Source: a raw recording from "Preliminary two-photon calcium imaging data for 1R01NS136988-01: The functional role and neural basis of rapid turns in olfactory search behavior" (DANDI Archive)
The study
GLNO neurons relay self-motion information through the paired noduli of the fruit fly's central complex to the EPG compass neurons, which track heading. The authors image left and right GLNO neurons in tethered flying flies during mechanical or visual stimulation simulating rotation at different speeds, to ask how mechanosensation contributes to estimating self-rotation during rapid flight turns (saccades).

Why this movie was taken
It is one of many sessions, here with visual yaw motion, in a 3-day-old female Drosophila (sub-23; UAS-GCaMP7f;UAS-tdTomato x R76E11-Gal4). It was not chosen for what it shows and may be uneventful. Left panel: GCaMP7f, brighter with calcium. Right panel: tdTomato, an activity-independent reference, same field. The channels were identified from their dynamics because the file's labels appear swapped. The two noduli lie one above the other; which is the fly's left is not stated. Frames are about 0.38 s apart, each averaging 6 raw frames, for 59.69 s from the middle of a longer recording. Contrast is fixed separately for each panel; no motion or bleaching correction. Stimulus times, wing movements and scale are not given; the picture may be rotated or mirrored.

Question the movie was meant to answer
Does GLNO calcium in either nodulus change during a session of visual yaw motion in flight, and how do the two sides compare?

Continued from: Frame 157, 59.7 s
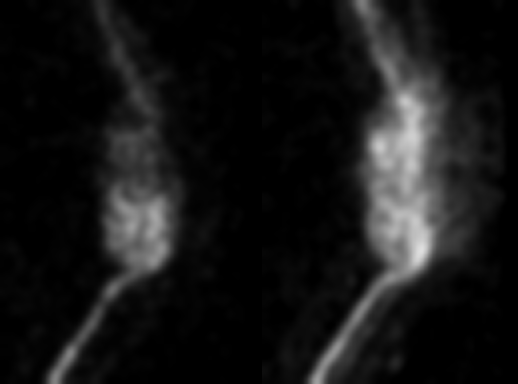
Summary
GLNO neurons bring self-motion signals into the paired noduli. There, connectome work shows, they provide input to PEN neurons (PMC9477501), which shift the EPG heading signal, so a left-right difference could encode turn direction and speed. Both GLNO populations changed calcium repeatedly, usually in opposition. The lower side began active, shut down by 3.1 s and yielded to the upper from 4.6 to 8.8 s. Lower bouts then lasted about six seconds (9.2 to 15.3 s and 46.7 to 53.2 s), one and a half to about two seconds (from 17.2, 21.8 and 26.0 s), or about four seconds with dips (38.6 to 42.9 s). Weaker rises came at 34.8 and 36.3 s, and another bout was starting at 59.7 s. The upper side led between most of them, longest at 4.6 to 8.8, 29.1 to 34.1 (with a lapse at 31.4 to 31.8), 43.2 to 46.3 and 53.6 to 58.9 s. Drive that reverses with turn direction is the likeliest cause, with inhibition possibly sharpening the exchanges. In walking flies, PEN calcium flip-flops between the noduli in much the same way as the fly turns (PMC5440168).

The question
Partly answered. GLNO calcium clearly changes in both noduli and mostly in opposition (correlation about -0.74). The lower side is strong at 0.0, 18.0 and 26.0 s and much reduced at 3.1, 40.6 and 53.2 s. The upper side rises less in absolute brightness, as at 5.0, 29.1 and 54.3 s, but relative to its own quiet level each side rises about four- to fivefold. tdTomato weakly follows GCaMP7f on both sides, with the same small slope in terminals and neurites, so this is mainly GCaMP7f light leaking into its channel; allowing for it, tdTomato in the noduli varies by only 5 to 7%. The swings on both sides are therefore mostly calcium. Unequal focus or expression could explain the difference in absolute size; in another session of the same fly the two noduli reached similar brightness. Without stimulus times, wing movements or known left and right, the movie cannot show whether visual yaw caused the changes, or each side's preferred direction.

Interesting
1. Both sides can be quiet together (25.3 and 31.4 to 31.8 s), and an upper lapse need not release the lower side (6.5 and 56.6 s). This suggests separate excitation rather than a simple mutual-inhibition switch. Moderately sure. Test: silence one side while recording the other, with motion-corrected GCaMP7f and tdTomato and the leak between channels removed.

2. The lower neurite lags its terminals at onset (26.0 to 26.4 s) and offset (40.6 and 53.2 s), by about 0.4 s overall. After a long bout the terminals often lose half their signal in 0.3 to 0.6 s, the neurite in about 1.3 to 1.5 s. GCaMP7f itself halves in about 0.28 s in another fly neuron (PMC10060165), so the sensor alone should not slow the neurite. Larger-calibre axons may exchange calcium more slowly. Sure of the lag, not its cause. Test: faster imaging of both compartments during brief optogenetic activation, with voltage imaging to check spiking.

3. Strong lower onsets from 17.2 s are spaced near multiples of 4.2 s (17.2, 21.8, 26.0, 34.8, 39.0, 47.1, 59.7 s), more regularly than random gaps would be, and the left-right difference tends to repeat after about 12.6 s, three such intervals. Another session of this fly repeats weakly at the same interval. This could reflect fixed-interval stimuli of varying direction or rhythmic turn attempts. Low confidence: the onsets were picked after the fact, smaller rises at 3.8 and 36.3 s do not fit, and some multiples pass without a surge. Test: align calcium with stimulus and wing records, and compare with flight in darkness.

